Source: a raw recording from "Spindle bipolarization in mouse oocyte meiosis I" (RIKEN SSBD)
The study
The authors ask how oocytes, whose meiotic spindles form without centrosomes, organise microtubules into a spindle, and what part kinetochores and the antiparallel microtubule crosslinker Prc1 play.

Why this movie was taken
It is one of the archive's recordings of control oocytes; the archive also holds recordings of oocytes expressing increased levels of Prc1, apparently for comparison. This oocyte is a control; strain and exact control treatment are not given. Left panel: EGFP-Map4 (microtubules, green) and H2B-mCherry (chromosomes, magenta), confocal, a maximum projection of 11 planes 4 µm apart, so depth is lost and overlap need not mean contact. Right panel: transmitted light, middle plane only, so it may not match everything on the left. 0.119 µm per pixel, field 53 µm. 150 frames about 5.01 min apart, 0 to 746.4 min; the stage at the first frame is not recorded, and no treatment time is given. 31 frames are missing and black. Jumps of the whole field are probably the microscope re-centring. Images are smoothed, gamma 0.8, with fixed contrast per channel for this movie; weak signal may be mostly background, and bleaching is uncorrected. The recording was not chosen for what it shows and may be uneventful.

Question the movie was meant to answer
How do the arrangement of microtubules and the positions of chromosomes change over time in a control oocyte?

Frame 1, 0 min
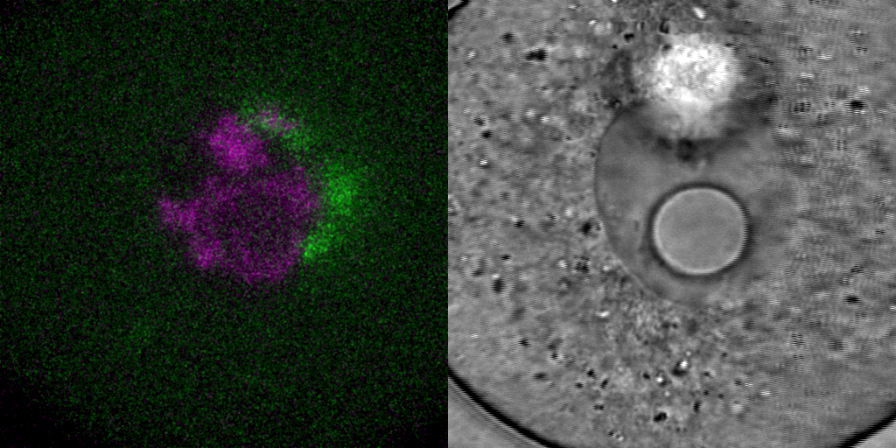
This is a fully grown mouse oocyte in prophase of meiosis I, still holding its nucleus, the germinal vesicle. Transmitted light shows that nucleus as a smooth, granule-free compartment about 24 µm across, containing one round nucleolus of about 11 µm. H2B marks chromatin wrapped around the nucleolus, with denser clumps toward the nuclear periphery. Such a perinucleolar arrangement is typical of transcriptionally quiet oocytes competent to resume meiosis.

Map4 reports no spindle yet. Its signal is weak and diffuse in the cytoplasm, with brighter patches along one side of the nucleus, probably microtubules around acentriolar microtubule-organising centres at the envelope. The bright granular ball beside the nucleus may be a droplet left by microinjection; its identity is uncertain.

In other work, Cdk1 activation breaks down the envelope, microtubules multiply around the condensing bivalents, and motors and crosslinkers sort them into a ball and then a bipolar spindle. Without centrosomes, no pair of ready-made poles sets the axis. Prc1 holds antiparallel microtubules together, and kinetochores can concentrate such factors near chromosomes. This control should show how microtubules and chromosomes organise each other without added Prc1. For now the envelope appears intact, keeping most cytoplasmic microtubules away from the chromosomes.

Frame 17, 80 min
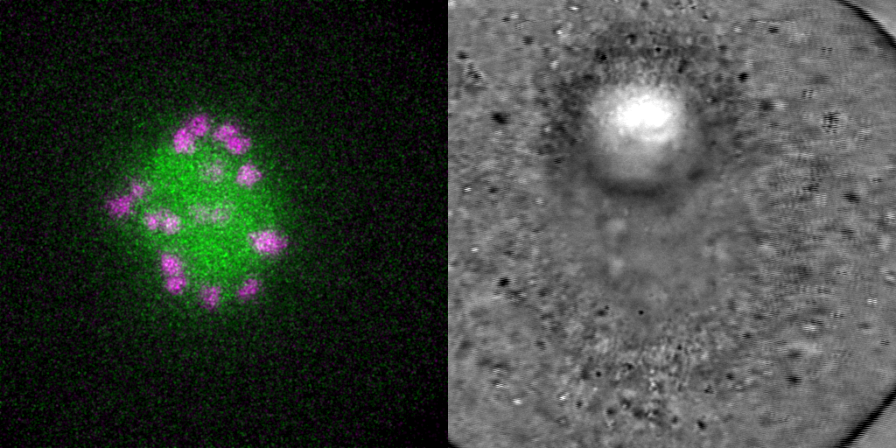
The oocyte has resumed meiosis and replaced its nucleus with an apolar ball of microtubules carrying condensed chromosomes on its surface. By 15 min the nucleolus had dissolved and the nuclear outline was buckling, while chromatin had drawn into clumps and a tighter ring where the nucleolus had probably been. Map4 patches still sat around it. By 25 min microtubules extended among the chromosomes, so the envelope no longer kept them apart, probably after Cdk1-driven disassembly of lamina and pores.

The patches merged into one mass by 40 min. Chromosomes then separated more slowly, from a few clusters to a dozen or so distinct bodies, many now around the rim of a ball roughly 20 µm across. Those overlying its centre may lie above or below it. Microtubule growth and plus-end-directed forces on chromosome arms probably push them outward, as in other mouse oocytes. No poles or spindle axis are evident, so bipolar sorting has yet to show.

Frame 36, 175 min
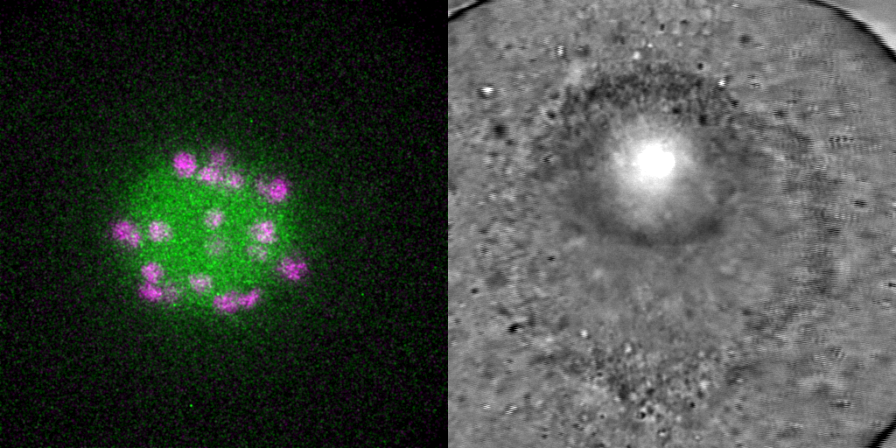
The oocyte is still in its apolar phase: after some 150 min without an intact nucleus, chromosomes ride on a microtubule ball that has neither poles nor an equatorial belt. H2B now resolves roughly seventeen to twenty bodies, close to the twenty bivalents expected in mouse. Many keep recognisable neighbours from 130 to 175 min, so the earlier scattering has given way to slow local shifts. Map4 brightness is about steady, suggesting assembly and loss are nearly balanced.

The chromosome shell has slowly changed from slightly longer than wide to about 23 by 19 µm. This could be the first sorting along an axis, but rotation or pressure from the adjacent droplet would look similar, and chromosomes have not aligned across it. Probably antiparallel sorting has yet to outweigh isotropic outward forces, and most kinetochores lack stable end-on attachments, as at this stage in other mouse oocytes. Granules, probably including mitochondria, now ring a cleared zone wider than the ball.

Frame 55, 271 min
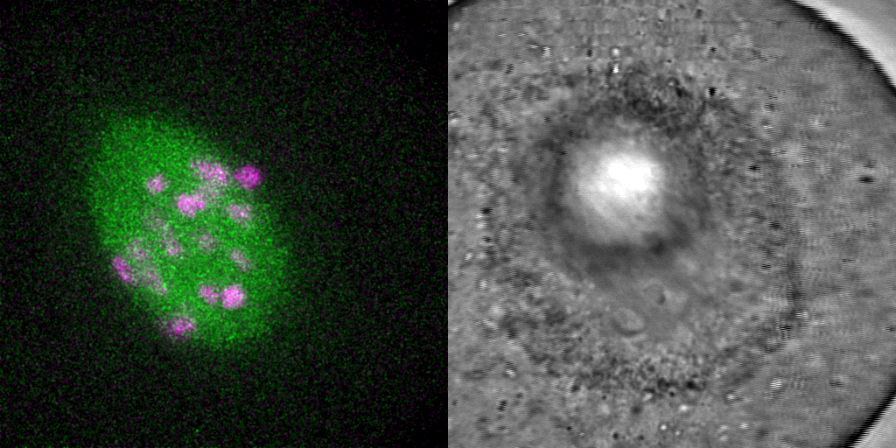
The microtubule ball has broken its symmetry and is elongating into an early, broad-ended spindle. Through 205 min it stayed nearly round, with chromosomes over its surface, so the slight lengthening at 175 min was not clearly the start. By 240 min chromosomes lay mostly along two opposite flanks, leaving two ends of the Map4 mass free of them. Lengthening was then quick: by 255 min the mass had become an oval, now about 30 by 20 µm. Its Map4 signal covers more area without obvious dimming, so polymer probably increased too.

Kinesin-5 sliding of antiparallel microtubules, bundled by crosslinkers such as Prc1, probably drives the extension, carrying minus ends outward. Rotation or flattening of a ball fits less well, since chromosomes rearranged as the ends emerged.

The chromosomes now occupy a wide, uneven band between the ends, with some still at the surface. This is not yet a metaphase plate, so many attachments are probably still immature, and neither pole is focused.

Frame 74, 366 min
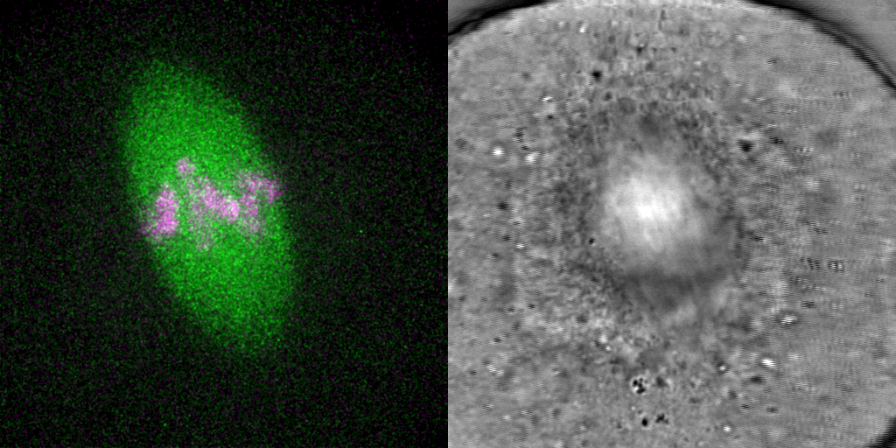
The oocyte has turned its early spindle into a bipolar one, gathered the chromosomes at the equator and begun to shift the spindle toward the cortex. Congression came first and fast: by 286 min most chromosomes formed an oblique band, with one straggler toward a pole, and by 301 min all visible ones had reached it. The Map4 mass lengthened more slowly, from about 32 to 35 µm, while narrowing, and its ends tapered. By 326–336 min the band lay nearly perpendicular to the axis.

Antiparallel sliding, with focusing of minus ends, probably shapes the spindle, while kinetochore motors and plus-end forces on arms bring bivalents to the equator. This can precede stable bi-orientation, as in other mouse oocytes.

From 356 min the band looks looser, with chromosomes offset along the axis, one by about 5 µm at 366 min. Ongoing attachment correction could explain this, though tilt would look similar. Homologues have not separated. The spindle's centre stayed within about 3 µm of the oocyte's until 301 min, then drifted along the spindle axis to about 7 µm away. Its leading pole is still roughly 10 µm below the cortex, but migration has probably started, slowly.

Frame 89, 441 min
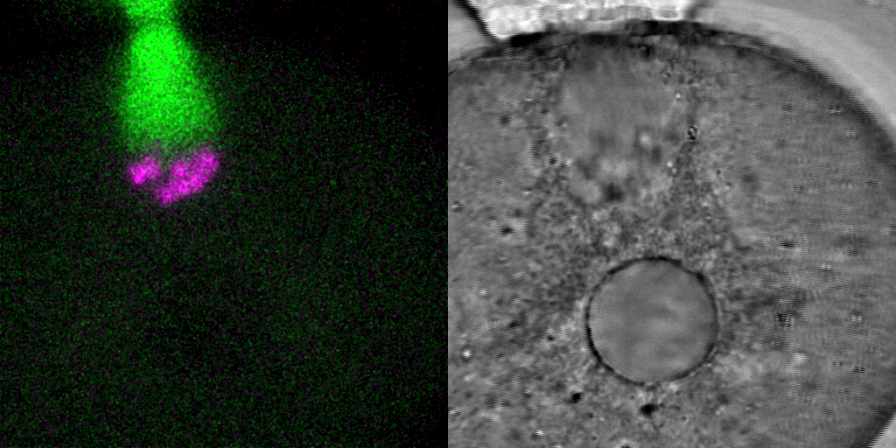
The oocyte has completed spindle migration, separated its homologues and nearly cut off the first polar body. The spindle moved along its axis, covering about 5 µm between 366 and 386 min and slowing afterwards, until by 416 min its leading pole lay about 2 µm beneath a still smooth cortex. Actin-based forces probably drive this. Meanwhile it shortened from about 36 to 32 µm and became barrel-shaped. One chromosome stood about 7 µm off the plate toward that pole from 386 to 416 min. In mouse oocytes, rare misaligned bivalents do not stop meiosis I [PMC3898714], though this one may have joined in the missing frame.

By 426 min the H2B sets were already about 25 µm apart and a polar body bulged out around the cortical pole; by 431 min they were about 30 µm apart. Anaphase and protrusion thus fell within 10 min. In other mouse oocytes, Cdk1 inactivation triggers anaphase and actin polymerisation that propels the spindle into the cortex [PMC6168559]. A faint H2B spot trailed the retained set by about 6 µm, then merged with it by 441 min; it could be the partner of the off-plate chromosome.

A thin Map4-poor band crosses the midzone, probably where dense antiparallel overlaps, typically Prc1-rich, exclude the probe. From 431 to 441 min the ring squeezed the midzone from roughly 10 to 5 µm, brightening Map4 by compaction, and the retained chromosomes compacted. The neighbouring ball, now smooth and sharp-edged, fits an injection droplet better.

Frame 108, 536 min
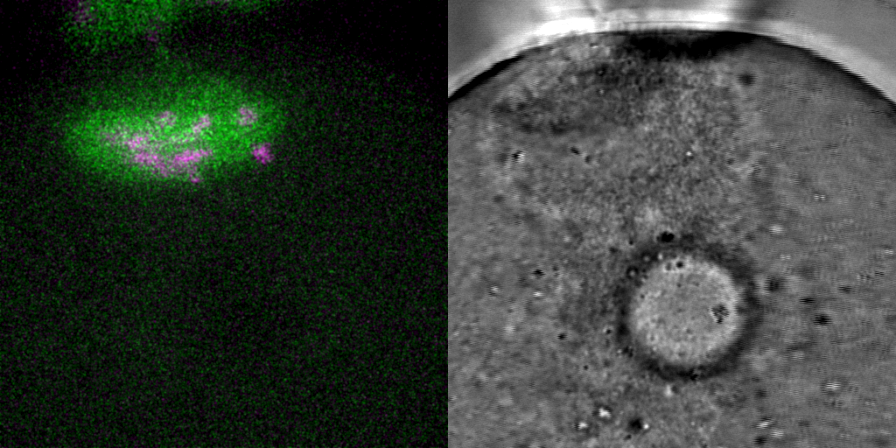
The oocyte has all but finished cutting off its first polar body and gone straight into meiosis II, building a second spindle around the retained chromosomes. The bridge narrowed from about 4 µm at 456 min to 3 µm by 461–491 min, while Map4 dimmed in the wedge of microtubules behind it, probably through disassembly plus some bleaching. H2B stayed in one compact, curved plate about 10 µm wide until 491 min, with no nucleus forming. Mouse oocytes normally enter meiosis II without interphase and rapidly rebuild a bipolar spindle [PMC4418673]; partial cyclin B loss followed by Cdk1 reactivation is the usual explanation, not measured here.

The switch was progressive. From 506 min the plate spread sideways, to about 12 µm at 511, 15 at 521 and 17 at 526 min, while Map4 gathered in a band along its cortical side, at right angles to the old spindle, as the wedge faded. By 536 min an oval Map4 mass about 26 by 12 µm surrounded separate chromosomes, its long axis parallel to the cortex. Microtubules probably regrew from chromatin and acentriolar organising centres, reusing some older polymer. Unlike the first spindle, this one elongated without a prolonged ball phase. Chromosomes remain scattered along it, one near an edge, so it is prometaphase II. A faint Map4 strand still points to the polar body, so a complete cut cannot be judged.

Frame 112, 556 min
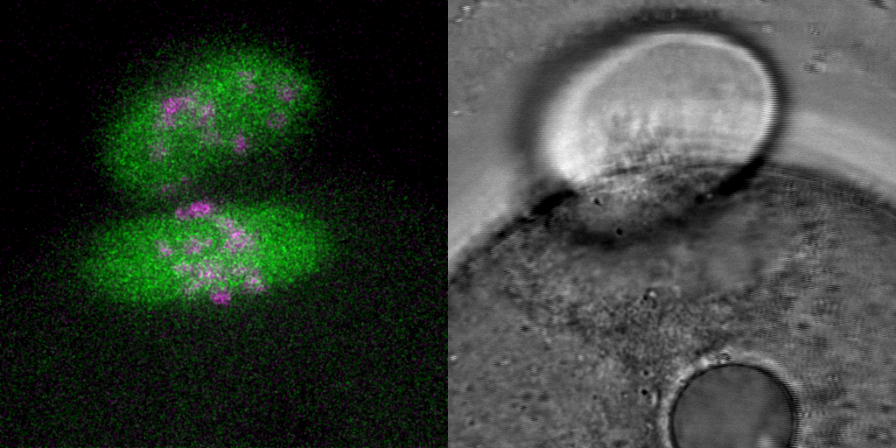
The oocyte is organising its meiosis II spindle along one axis and drawing its chromosomes to the middle. The Map4 mass has lengthened only slightly, from about 27 to 29 µm, and keeps its width and its orientation roughly parallel to the cortex. H2B bodies that spread along about 18–20 µm at 536 min now occupy about 12 µm. By 551 min both spindle ends were largely free of chromosomes. Congression, probably by kinetochore motors and polar forces on arms, thus outpaces elongation. This is still late prometaphase II, because the band is broad and bodies sit at both the cortical and inward-facing flanks.

The polar body, now in view, holds an elongated Map4 mass about 26 by 12 µm, nearly as long as the oocyte's spindle but dimmer, while the side facing the oocyte is Map4-poor. H2B bodies spread through much of that mass and form no plate. It may be a loosely organised spindle or leftover microtubules with abundant probe; whether it is bipolar cannot be judged. Its chromosomes have not visibly re-formed a nucleus. The Map4 bridge is no longer evident, consistent with disassembly or abscission, though neither proves separation.

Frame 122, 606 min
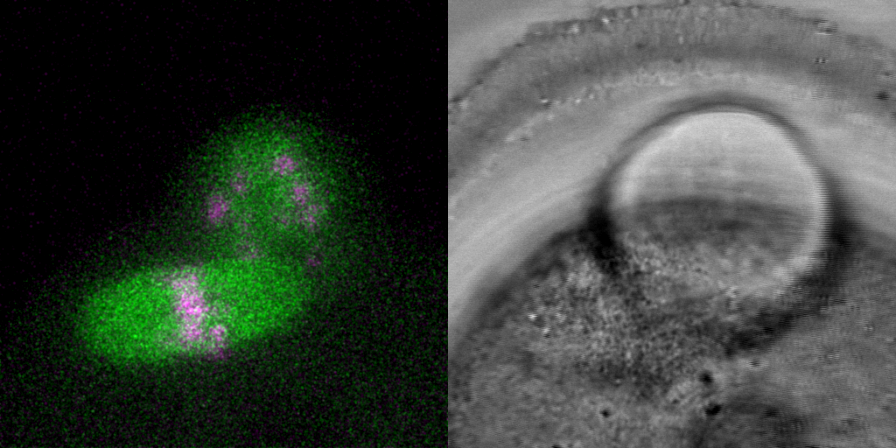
The oocyte has turned its prometaphase II spindle into a metaphase II-like one by packing the chromosomes into an equatorial plate. The H2B band tightened from about 13 µm along the axis to roughly 8 µm by 581 min, held near that, then narrowed to 4–5 µm by 606 min, apart from one body slightly off the plate at its inward-facing edge. The Map4 spindle stayed about 28–30 µm long and kept its brightness. Alignment therefore came from chromosomes moving within a nearly finished scaffold, probably as sister kinetochores attached to opposite poles, although some narrowing could reflect the plate turning edge-on.

The polar body shifted from over the spindle's middle toward one end, mainly by 571 min. Rolling of the oocyte would explain this as well as spindle sliding. The polar body's Map4 has dimmed relative to the spindle, suggesting microtubule or probe loss, unless it moved deeper. Its chromosomes remain scattered, with no organised spindle.

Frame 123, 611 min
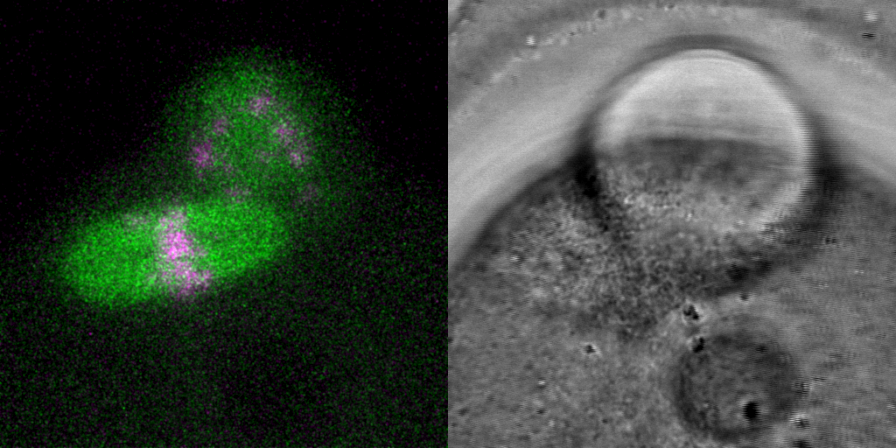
The oocyte is holding its metaphase II-like spindle, with no sign of anaphase. The Map4 scaffold keeps its length of roughly 27 µm, its brightness and its angle to the cortex. The spindle and polar body shift together by several micrometres, which fits re-centring rather than migration.

The chromosomes change only locally. The H2B body that stood off the inward-facing edge of the plate now merges with it, leaving that edge about 5–6 µm broad, and a faint H2B patch lies on the cortical flank toward one pole. Small kinetochore-driven movements could explain both, but plate tilt or noise over a single 5 min step could too, so the alignment looks good but not fully settled. In other mouse oocytes, Emi2 restrains the APC/C at this stage and keeps sister chromatids together until fertilisation; this movie does not measure that.

The polar body's chromosomes remain scattered, without a spindle.

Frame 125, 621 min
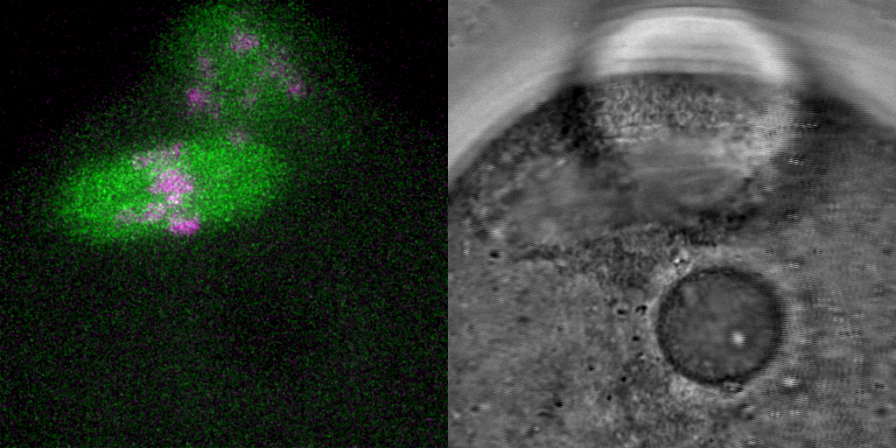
The oocyte's meiosis II plate has lost some of its alignment while the spindle around it holds. At 616 min the H2B band was still compact, about 5–6 µm along the axis; by 621 min bodies on both the cortical and inward-facing flanks trail toward the same pole, spreading it to roughly 10 µm, while a central cluster stays at the equator. The Map4 spindle remains about 27 µm long, so collapse did not cause this.

Anaphase would send two sets to opposite poles, so this one-sided spread fits it poorly. Tilting a flat plate should widen its middle more than its edges, though a bowed or rotating plate could contribute. More probably, some sister kinetochores have lost or are correcting attachments and slid poleward along peripheral microtubules. This happened within one interval, so persistence is untested, but it strengthens the view that alignment was unsettled.

Transmitted light now shows a smooth zone beneath the polar body edged by granules, consistent with organelle exclusion from the spindle, although focus has shifted.

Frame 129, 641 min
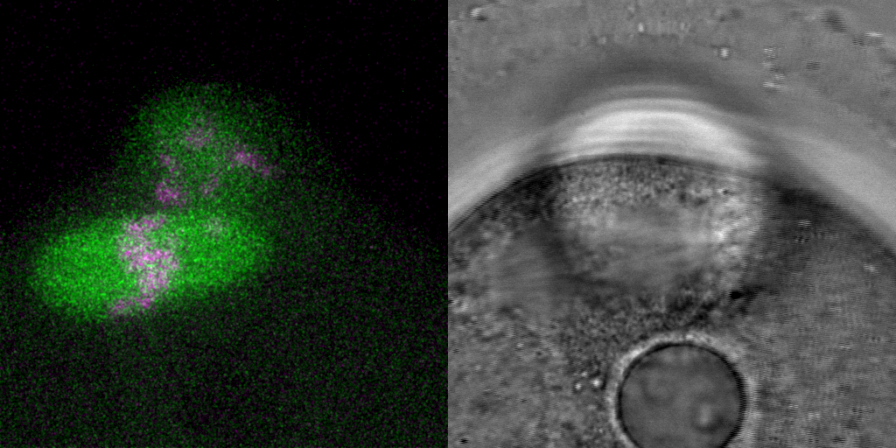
The oocyte has drawn its trailing chromosomes back toward the equator, so the misalignment at 621 min was temporary. By 636 min the H2B band had narrowed from about 10 to 7 µm, and by 641 min it formed an almost continuous, slightly oblique plate, with only a small tail on the inward-facing flank toward the same pole. With 626 and 631 min missing, the return could have been quick or gradual. The Map4 spindle stayed about 27–28 µm long.

Reversal without two separating sets rules against anaphase. It fits kinetochores correcting attachments and congressing again, probably through CENP-E-like motors and renewed bi-orientation, although a plate that rocked and turned back edge-on could look similar.

The faint H2B patch seen toward the opposite pole now overlies the spindle's cortical flank. It shifted more with the polar body's chromosomes than with the plate, so it probably belongs to the polar body, which has settled about 2 µm closer in projection and still lacks a spindle.

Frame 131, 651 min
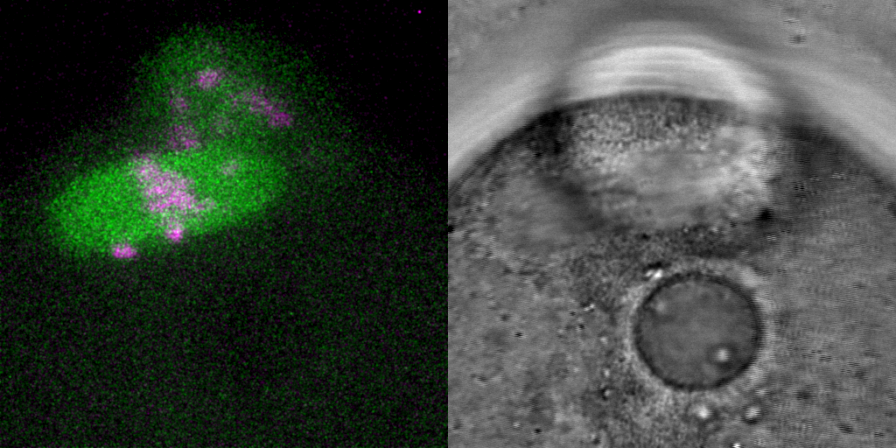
The oocyte has lost alignment again, this time through one clearly separate chromosome body rather than a broad spread of the plate. The inward-facing tail at 641 min had resolved by 646 min into a compact H2B body toward the same pole. At 651 min it sits about 6-7 µm from the plate's centre along the axis, at the spindle's edge. Most of that displacement came in the first interval, so it has slowed, and a second body marks the plate's inward-facing end. The main cluster stays near the equator, and the Map4 spindle keeps its length near 28 µm.

One straggler without a matching opposite set is not anaphase. Its kinetochores probably bind mainly one pole, or attach laterally to peripheral microtubules, although tilt could exaggerate the offset. The recovery described at 641 min was therefore incomplete: the same flank and pole suggest a recurrent attachment problem, though identity across the gaps is uncertain.

The polar body still lacks a spindle.

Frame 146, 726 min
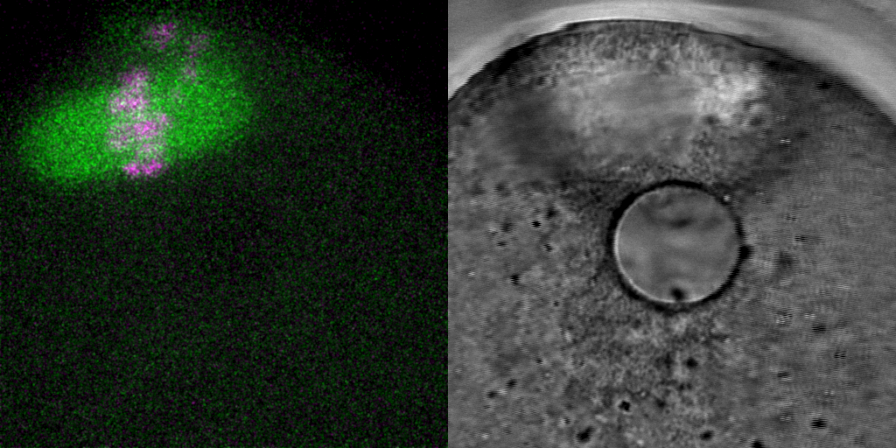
The oocyte has recovered the straggler and kept a metaphase II-like spindle for another 75 min, without anaphase. By 666 min, the next frame available after 651, no H2B body stood apart toward that pole, and the chromosomes formed a band about 6–7 µm along the axis. Smaller excursions followed on the inward-facing flank, and not all to one side: at 681 min a body stood a few micrometres toward the opposite pole, and at 701 and 711 min faint bodies lay toward the earlier pole as the band loosened to 8–9 µm. By 726 min it was about 7 µm again. The Map4 spindle stayed near 28 µm long throughout.

Alignment is therefore a dynamic balance on a stable scaffold, probably because kinetochores repeatedly correct attachments and poleward drift is met by renewed congression. The return, and excursions to both sides, weaken the idea of a lasting defect at one pole, although rocking of the plate could add to these changes. The sustained absence of two separating sets fits metaphase II arrest.

The polar body settles further over the oocyte, so its chromosomes lie closer to the spindle in projection and some may overlap the plate's cortical end. One faint H2B body, steadily 8–10 µm from the plate, has drifted across the spindle with them and probably belongs to the polar body. They still show no plate or organised spindle.

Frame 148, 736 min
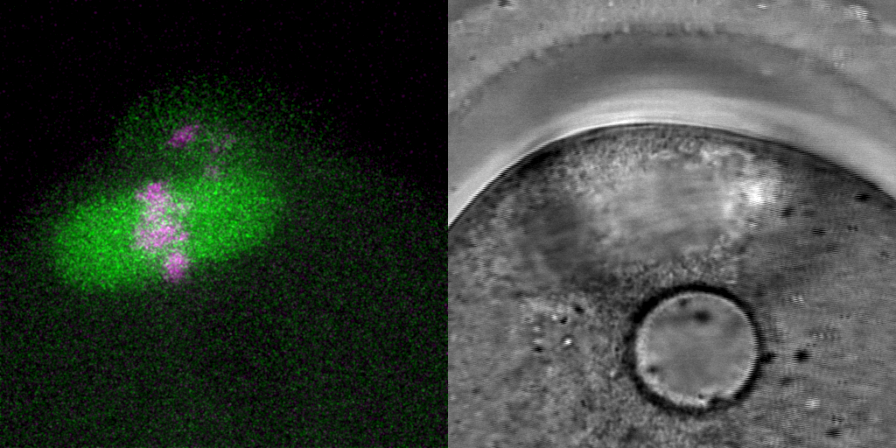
The oocyte is still holding its meiosis II spindle, and again only a few chromosomes at the plate's edge have moved. The Map4 spindle remains about 28 µm long with similar brightness and tilt. It moved together with the cortex and droplet, which fits re-centring of the field rather than migration. The main H2B cluster spans about 6-7 µm along the axis. On the inward-facing flank, the two side-by-side bodies of 726 min are replaced by one rounder body, roughly 2 µm nearer one pole and narrowly set apart from the cluster.

Kinetochores probably keep pulling such peripheral chromosomes back and forth, although a slight roll of the plate could stack the two bodies in projection. No two separating sets have appeared, so arrest still fits.

The polar body's chromosomes remain scattered without a spindle. A Map4-dim gap now separates its brightest H2B body from the plate, so that body at least does not lengthen the plate's cortical end.

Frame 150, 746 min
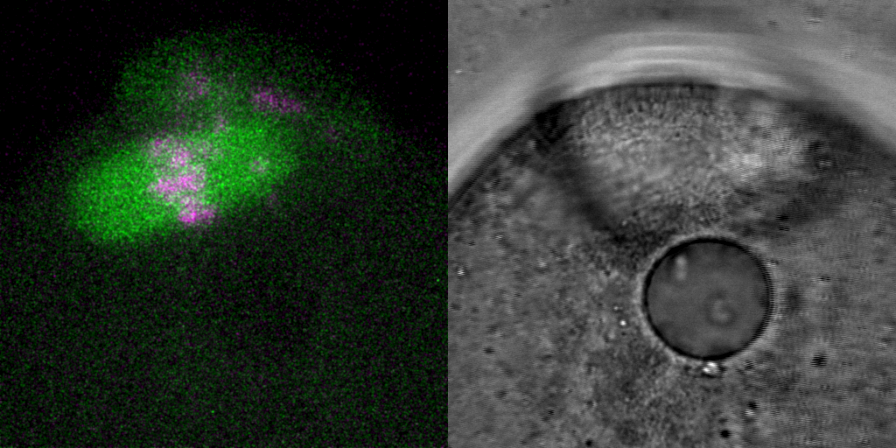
The oocyte ends the recording still holding a metaphase II-like spindle, without anaphase. The Map4 scaffold stays near 28 µm long, with similar brightness and angle, and shifts together with the cortex and droplet, as expected from re-centring.

The peripheral body set apart at 736 min became drawn out along the spindle axis by 741 min, with H2B linking it to the main cluster, and by 746 min it adjoined a looser band about 7–8 µm broad. Kinetochore pulling and renewed congression probably explain this, although rolling or a changed viewing angle could also stretch and merge bodies in projection.

A faint H2B body overlying the spindle about 8–9 µm from the plate is probably not a new straggler. It lies toward the pole opposite to the clear straggler of 651 min, and a body at that position has been traceable since before then, fading and brightening as it moved across the spindle with the polar body's chromosomes. The elongated H2B body in the polar body has likewise been seen before. Both probably belong to the polar body and brighten as they re-enter the imaged depth. Projection still leaves full alignment of the oocyte's own set unproven, and no polar-body spindle is evident.

